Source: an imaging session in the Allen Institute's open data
# One motor cortex cell earns water with a steady signal, and its neighbours lapse for 45 seconds

Neurons in the upper layers of cortex are usually pictured as silent, with occasional bursts. Many of the 27 cells followed here, in one mouse's motor cortex, instead held a standing level of activity and moved above and below it. One of them was wired to a water spout. When the task got harder, that cell did not come to burst at the right moment. Its whole level rose, during trials and between them alike.

The clearest evidence that a standing level was real activity came near the end, from that cell's neighbours. For 45 seconds most of the cells sank together, some by a quarter of their brightness, and the mouse missed four rewards in a row. Then most came back within seconds, well before the next reward.

## The circuit and the task

Layer 2/3 of motor cortex combines input from sensory cortex, frontal cortex and thalamus, and passes the result to the deeper neurons that command movement. A brain–computer interface tests how flexible this circuit is by making reward depend on one chosen neuron, the conditioned cell. In published work on this task, that cell moved the spout in brief bursts, mostly in the last second before reward. It increased its activity within tens of trials, more than its neighbours did, with little change before the trial began (Daie and colleagues, 2026, bioRxiv preprint).

Here a head-fixed, water-restricted, six-month-old female was imaged with a two-photon microscope, 150 µm below the surface of primary motor cortex, at 58 frames per second. About 100 seconds of rest were recorded a few minutes before a 20-minute task. Each trial began with a tone. The spout then advanced from 7 mm away, at a speed proportional to how far the conditioned cell's fluorescence exceeded a zero point. If it arrived within 10 seconds, a lick released water. After a reward, the next trial waited until the cell's signal was briefly low.

The mouse earned 82 rewards in 93 trials. It began licking before the spout had finished its journey on 94% of rewarded trials, so it probably knew the apparatus, although its training history is not recorded. Licks registered only when the tongue touched the spout.

The identity of the cells is uncertain. The mouse carried a genetic driver for excitatory neurons, but the records name no calcium indicator or virus. The experimenter picked the cells by hand. Percentages below are changes in fluorescence, which includes light from surrounding tissue; they are not firing rates.

## The conditioned cell moved the spout without needing to burst

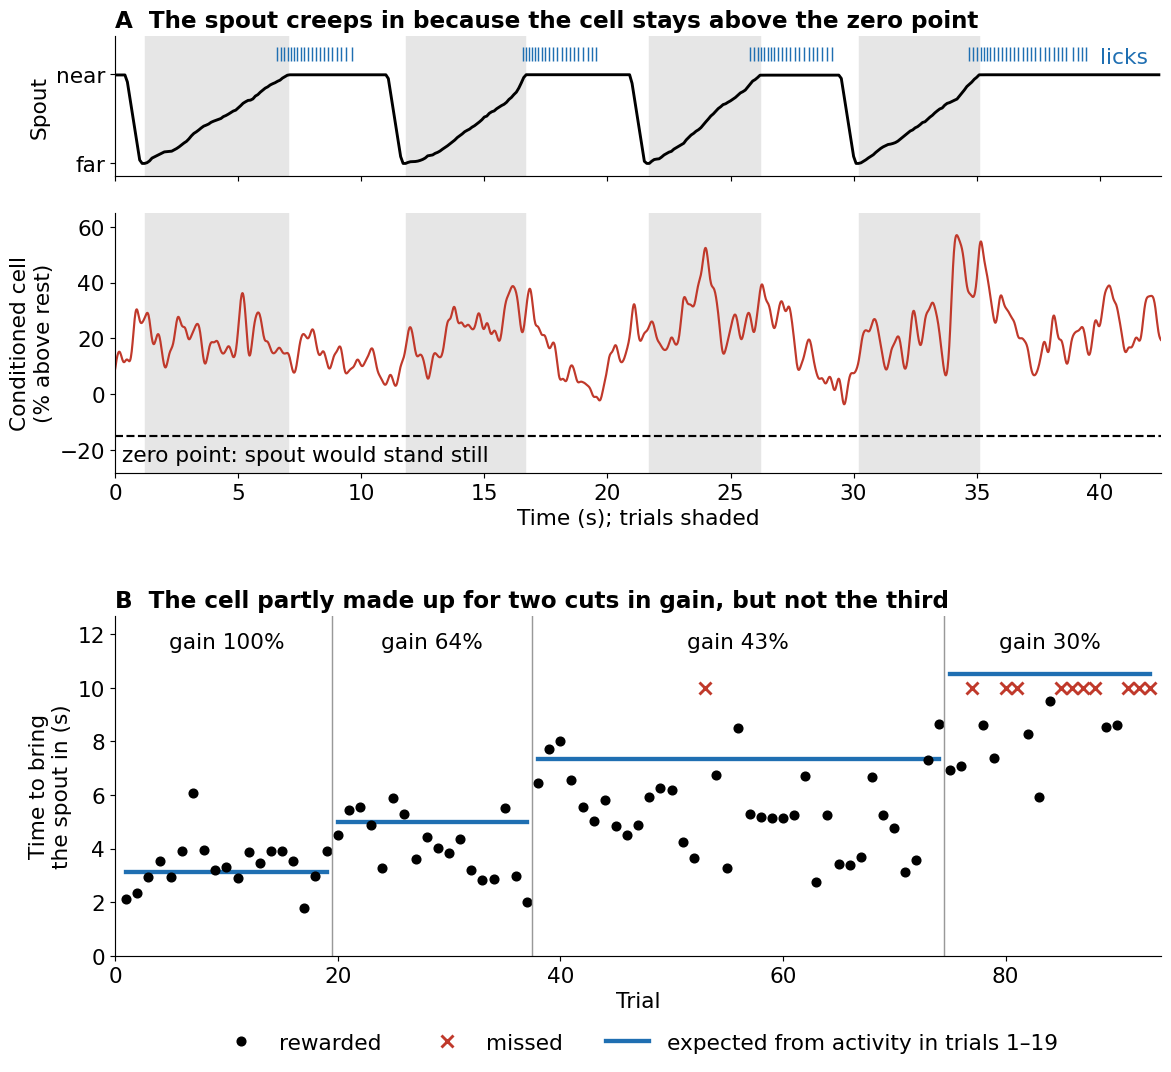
The zero point lay 15% below the conditioned cell's resting average, and the cell exceeded it in 94% of frames during the task. The spout therefore crept forward almost continuously. The last second of a typical rewarded trial covered 24% of the distance, close to the 21% expected at constant speed. Only 4 of 82 successes covered more than half the distance in that second.

Early success thus required no control at all. The cell's resting signal, replayed through the opening rule, would have won 96% of trials. That signal includes background light as well as firing.

The gain, meaning spout speed per unit of fluorescence, was then cut three times, to 64%, 43% and 30% of its starting value. The mouse won all 37 trials at the first two gains and 36 of 37 at the third. At that third gain the spout took a median of 5.3 seconds to arrive. Had the cell behaved as it did in the first 19 trials, the journey would have taken 7.3 seconds and succeeded 88% of the time. Its resting signal would have succeeded 45% of the time. Something in the cell had changed enough to matter.

The last cut left little margin, and the mouse won only 9 of 19 trials. It required an average level just over 12% above rest. The cell, which had been running at 19%, held 18% for ten trials and won seven. Over the last nine, which included the 45-second lull, it averaged 5% and won two. Rewards had held near five a minute and averaged about two at this gain.

## The cell's whole level rose, and so did that of several neighbours

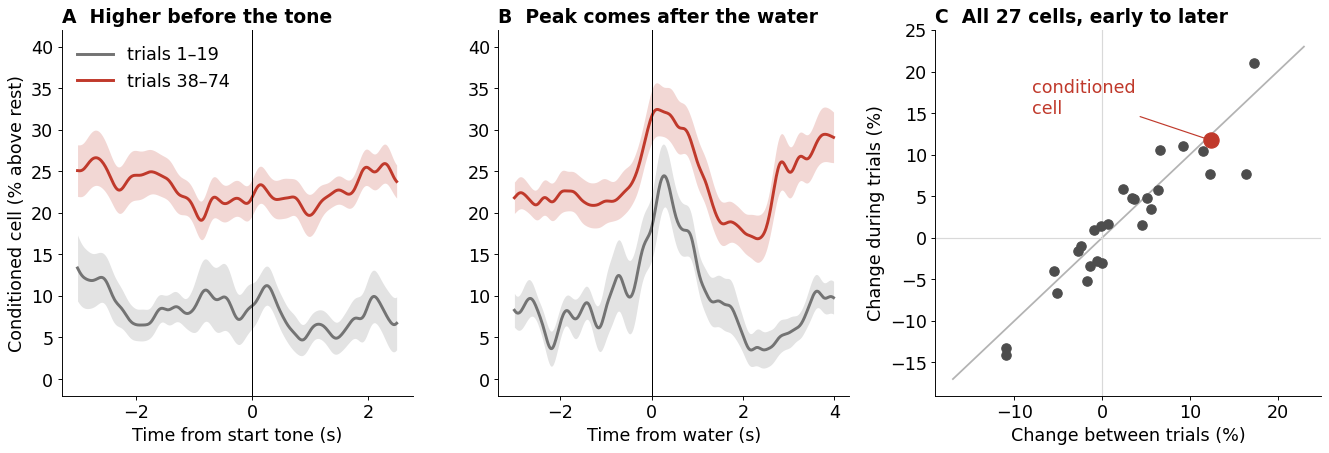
From the first 19 trials to the 37 trials at the third gain, the conditioned cell brightened by 12% while it controlled the spout (95% interval, 6 to 17%). It also brightened by 12% outside those periods, when extra activity earned nothing. The increase was already present before the tone. This differs from the published pattern of a change concentrated late in the trial.

The rise was only partly selective. The median neighbour changed by less than 2%, and the conditioned cell ranked second of 27. But one neighbour rose by 21%, three rose by 10 to 11%, and two fell by 13 to 14%. Across all the cells, the change during trials closely matched the change between them (correlation 0.93). These slow shifts ignored the structure of the trial, as either a change of state or drift of the image would.

The rise was also uneven. The conditioned cell ran 28% above rest in the five trials before the second cut, fell to 12% in the four trials after it, and averaged 21% over the next 33. Neither of the other cuts brought a comparable immediate drop. The cell fell again in the last two minutes, ending the final trial 8% below rest.

The image slid by about 7 µm over the session, which could change individual cells' brightness. A steady slide does not easily explain a level that rose, fell and rose again, and the cell reached its highest peak in the final minute, with the slide near its greatest. A contribution from drift remains possible.

A plausible mechanism is that reward sustains a state of engagement or posture that supplies steady input to some of these cells. The task asked for little more: because the spout added up the signal over seconds, a higher level worked as well as a burst. Each cut also loosened the requirement to be low between trials, and the median wait fell from about 5 seconds to 1 by the third gain. One session without an unrewarded control cannot tell learning from a change of state that would have happened anyway.

## The conditioned cell's best moment came too late to help

The conditioned cell did have a reliable peak, of about 13%. It began around the first licks and crested 0.2 seconds after the water, when the spout had already arrived. Some peak is expected by construction, because the journey tends to end while the cell is high. Imaginary trials started at random times produced only about 4% in this way (95% range, 1 to 8%).

The peak showed no lasting growth as the task hardened. It measured 14% at the first gain, 21% at the second, 9% at the third and 11% at the last. The cell also rose, more slowly, in ten unrewarded bouts of five or more licks, but not with one or two stray licks. Taken over all 34 unrewarded bouts, its response was not significant.

A possible source is input related to vigorous licking or the body movement that goes with it. Much of the cell's activity was shared with its surroundings: the other 26 cells predicted half of its second-to-second variation in stretches of the recording held back as a test. Their early relationship with it also predicted about 60% of its slow rise. Against a simple shared-input account, the neighbours most coupled to it at rest were no more likely to brighten than the rest (rank correlation 0.02).

## Each drink pushed the cells in opposite directions

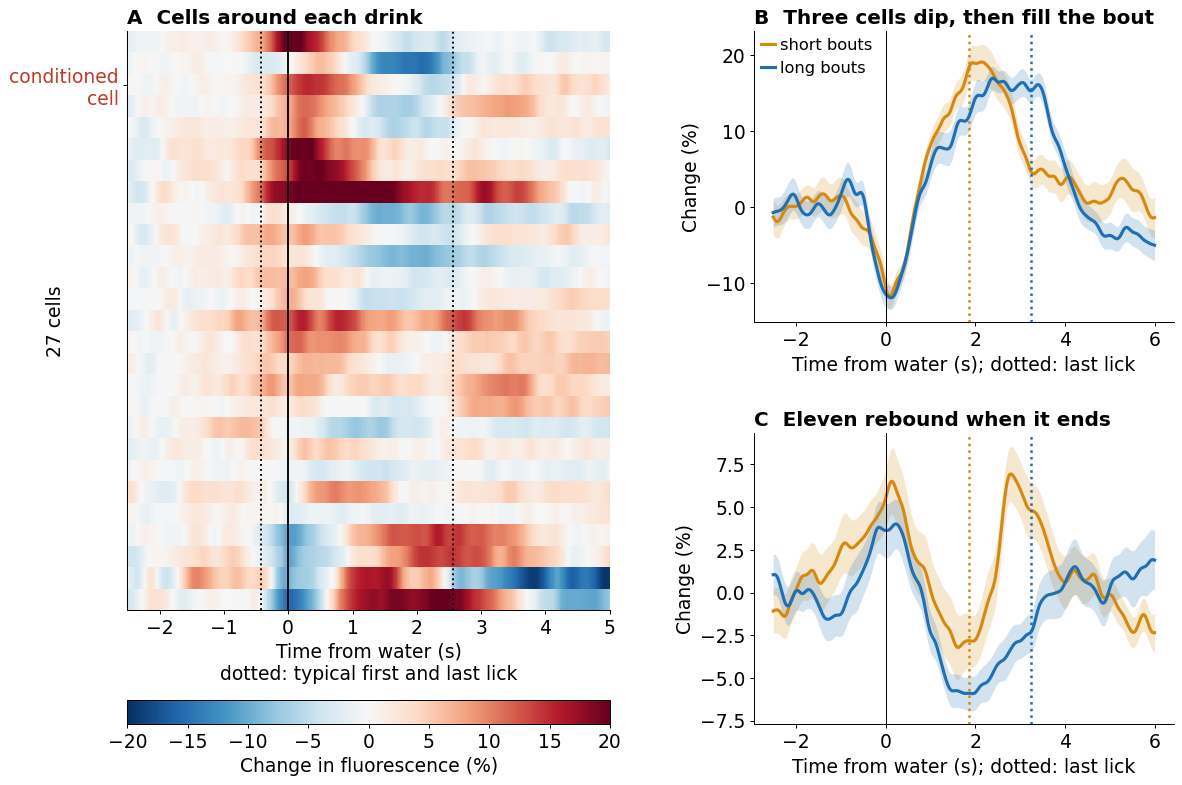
Drinking organised this population more widely than the start of the trial did. The mouse typically began licking the spout 0.4 seconds before the water and continued, about six times a second, until 2.6 seconds after it. Twenty-five of the 27 cells changed during some phase of the bout, judged against randomly shifted timing. The figure orders the cells using half of the rewards and shows the other half.

As the water arrived, 14 cells rose, by 5 to 20%, while three dipped by about 10%. A second or two later the balance had reversed. Those three now stood 13% above their starting level, and ten other cells had fallen below theirs. The trio made this swing from low to high on 81 of 82 rewards. When licking stopped, 11 cells rebounded and the trio subsided.

The reversal at the end followed the mouse's behaviour more closely than the time since reward. Short bouts ended 1.9 seconds after the water and long ones 3.2 seconds after. In both, the rebound was steepest about 0.4 seconds after the last lick, and the trio fell fastest 0.7 to 1.0 seconds after it. The rebound overshot only after short bouts, which were commoner late in the session. The trio also dipped and rose in the ten long unrewarded bouts, so a fresh drop of water was not required.

The brain shifted by about 2 µm as licking began, but the pattern across cells was nearly the same at moments with no detectable sideways shift (correlations of 0.94 to 0.99 for the three phases, the first from only a dozen moments). Nor was it all shared background light. Discounting the signal common to the population left 11 of the 14 early responses, all the mid-bout responses and most of the rebounds.

These cells seem to distinguish starting, continuing and ending a rhythmic action. Cerebellar neurons are known to signal both the start and the end of licking bouts (Gaffield and colleagues, 2022, eLife), so the pattern could be inherited through the thalamus. Local inhibition between groups could produce the opposite signs. Both are guesses. In either case, a standing level lets a cell signal by falling as well as by rising.

## For 45 seconds the standing activity gave way

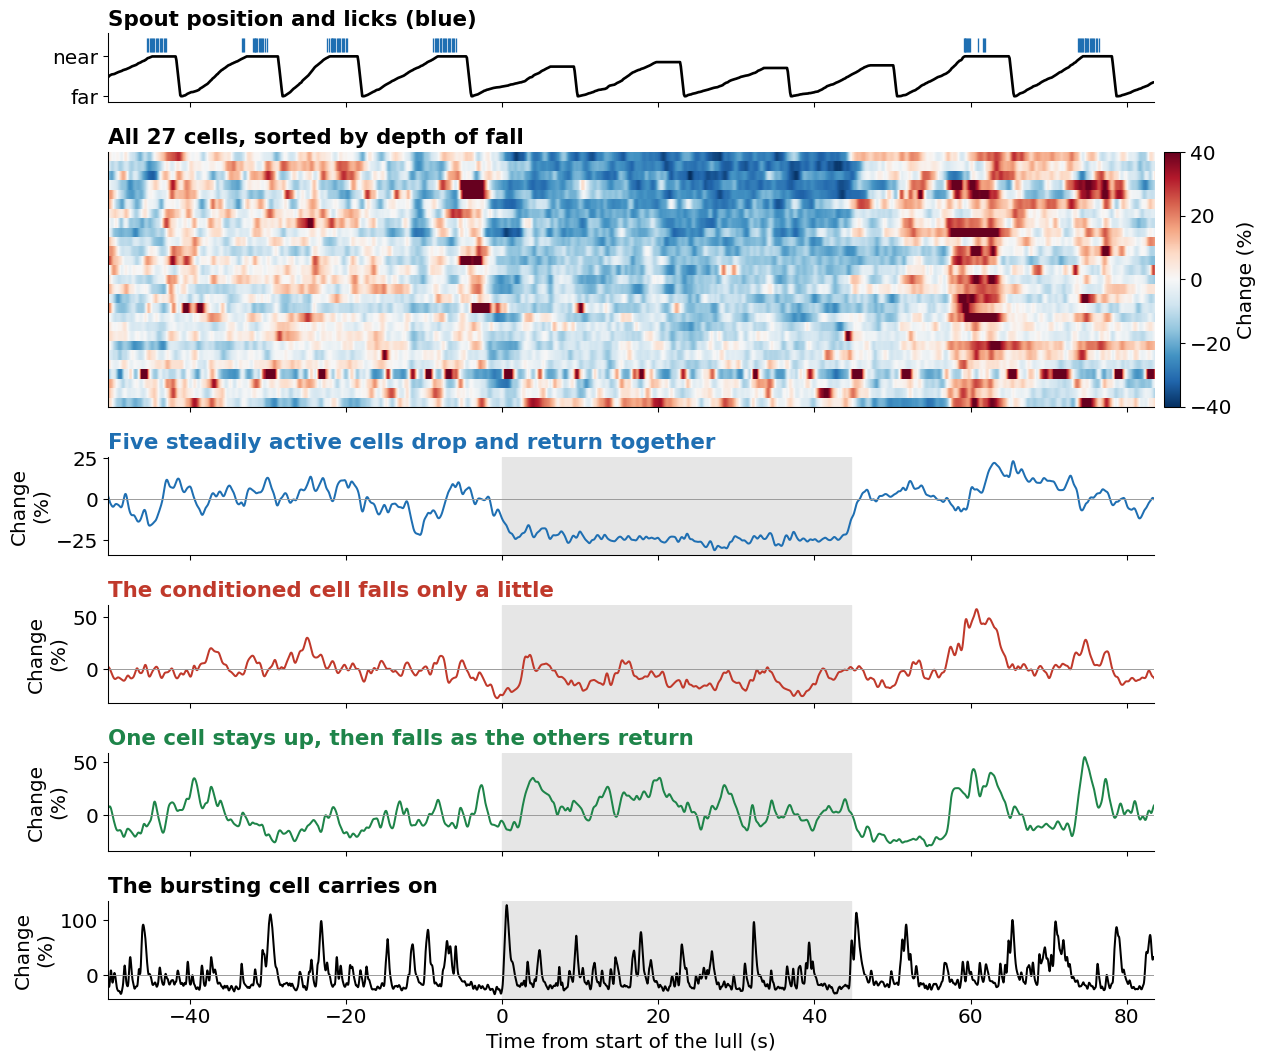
Almost 18 minutes into the task, after 80 rewards and at the lowest gain, the population changed state. A brief surge in several cells was followed by a fall in 26 of the 27. The median cell dropped 13% relative to the minute or so on either side. Seventeen fell further than in any earlier stretch of the same length. The absence of drinking does not account for this, since the median drop was still 11% relative to nearby periods without licking.

Five steadily active cells, including the drinking trio, showed the change most sharply. They fell by 20 to 28% and stayed down for 45 seconds. Their other dips of comparable depth never lasted more than about 4 seconds. In the preceding three minutes, 19 of the 27 cells had been above their lull level more than 90% of the time. What had looked like their baseline therefore probably included continuous firing, their own or that of the processes around them.

A loss of light or focus is an unlikely cause. The image stayed within about 2 µm of its position and the estimated depth was unchanged. One cell went on bursting at four-fifths of its usual size, and its floor between bursts did not fall. Another, normally among the strongest responders to the first licks, stayed slightly above its usual level, then dropped by 28% just as the others returned. Input also still reached the circuit: two of the five depressed cells, taken together, answered all three tones in the lull with rises of 13 to 15%.

Recovery was abrupt. The five cells returned within about 4 seconds of one another, in mid-trial, with no tone or reward to prompt them, and the median cell came back to within 3% of its usual level. Twelve seconds later most of the population surged, and two seconds after that the mouse was rewarded. Three cells that had stayed low joined this surge but then fell most of the way back, so they may follow bouts of movement.

The conditioned cell was only modestly affected, falling 10%. With little margin at this gain, that was enough to accompany four straight misses. It sank lower still in the last three trials, all missed, when the five cells had largely recovered, so its level was not simply tied to theirs.

My best guess is that the lull was a lapse in arousal or engagement. Mice are known to switch abruptly into disengaged states, which are more likely when the pupil is unusually small or large (Hulsey and colleagues, 2024, Cell Reports). Cholinergic and noradrenergic axons carry an arousal signal across the cortex (Collins and colleagues, 2023, eLife), and its withdrawal could lower many cells at once. No pupil or body measurements were available to test this. The spout stopped 1 to 2 mm short, so the lack of recorded licks says little. This was also a single episode, and it cannot show whether failure brought on the lull or the lull brought on failure.

## The same partnerships were present at rest

Pairs of cells that fluctuated together before the task tended to do so during it. Across 351 pairs the two patterns correlated at 0.66, higher than in any of 2,000 shuffles of cell identity. The tightest group, a different five cells that surged together, had an average pairwise correlation of 0.70 at rest and 0.56 in the task. It included the three cells that stayed low after the lull. The drinking trio were loosely linked at rest (about 0.25) and more strongly in the task (about 0.5).

The task thus appears to have recruited groupings that already existed, through shared input or local connections. Shared background light and spontaneous movements could inflate the resemblance.

The start tone reached this network quickly but weakly. Fifteen cells rose after it, typically by 4%, and five of these responses stood out from the common signal, reaching half their size in 50 to 140 milliseconds. The conditioned cell was not among the five. The tone coincided with the spout reversing direction, so these responses may not be purely auditory.

## One cell kept bursting, and one ignored the task

The most unusual cell looked the most like a textbook cortical neuron. From a flat floor it produced 419 bursts, each roughly doubling its fluorescence for about 0.4 seconds. It averaged 21 bursts a minute at rest, 21 during the task and 21 in the lull, although its rate varied from 16 to 24 across the four gains. Its median correlation with the other cells was close to zero. Its only clear partner (0.40), a member of the drinking trio, echoed the bursts at a tenth of their size and may simply have caught its light.

The task changed when this cell burst, while leaving the overall count much the same. The rate dropped to 6 a minute in the half second after water, rose to 31 during drinking, and fell to 12 after the last lick. The cell also responded within about 0.1 seconds when the spout withdrew. It may receive touch or mouth-related input that bypasses whatever sets its neighbours' level, or it may belong to a different cell class.

Just one cell showed no reliable response to the tone, the spout's withdrawal or any phase of drinking. It was far from silent. It produced 15 large transients, 11 of them while the tight five-cell group was in the top tenth of its activity. It may follow occasional body movements that the task did not measure.

## What this session adds

In this mouse, the signal that earned water was mainly a slowly changing level, on which a faster and very regular drinking pattern was superimposed. The level was partly shared among cells, rose enough to offset part of two cuts in gain, and sagged in the last two minutes.

Sustained, state-dependent activity is often associated with inhibitory interneurons, whose subtypes in visual cortex respond to arousal in opposite directions (Bugeon and colleagues, 2022, Nature). Some of these cells could be interneurons. Hand-picking bright cells, or a slow indicator, could give a similar impression. Identifying the cells and watching the pupil through another such lull would show whether the standing level belongs to a particular cell class or reflects how awake the mouse is.

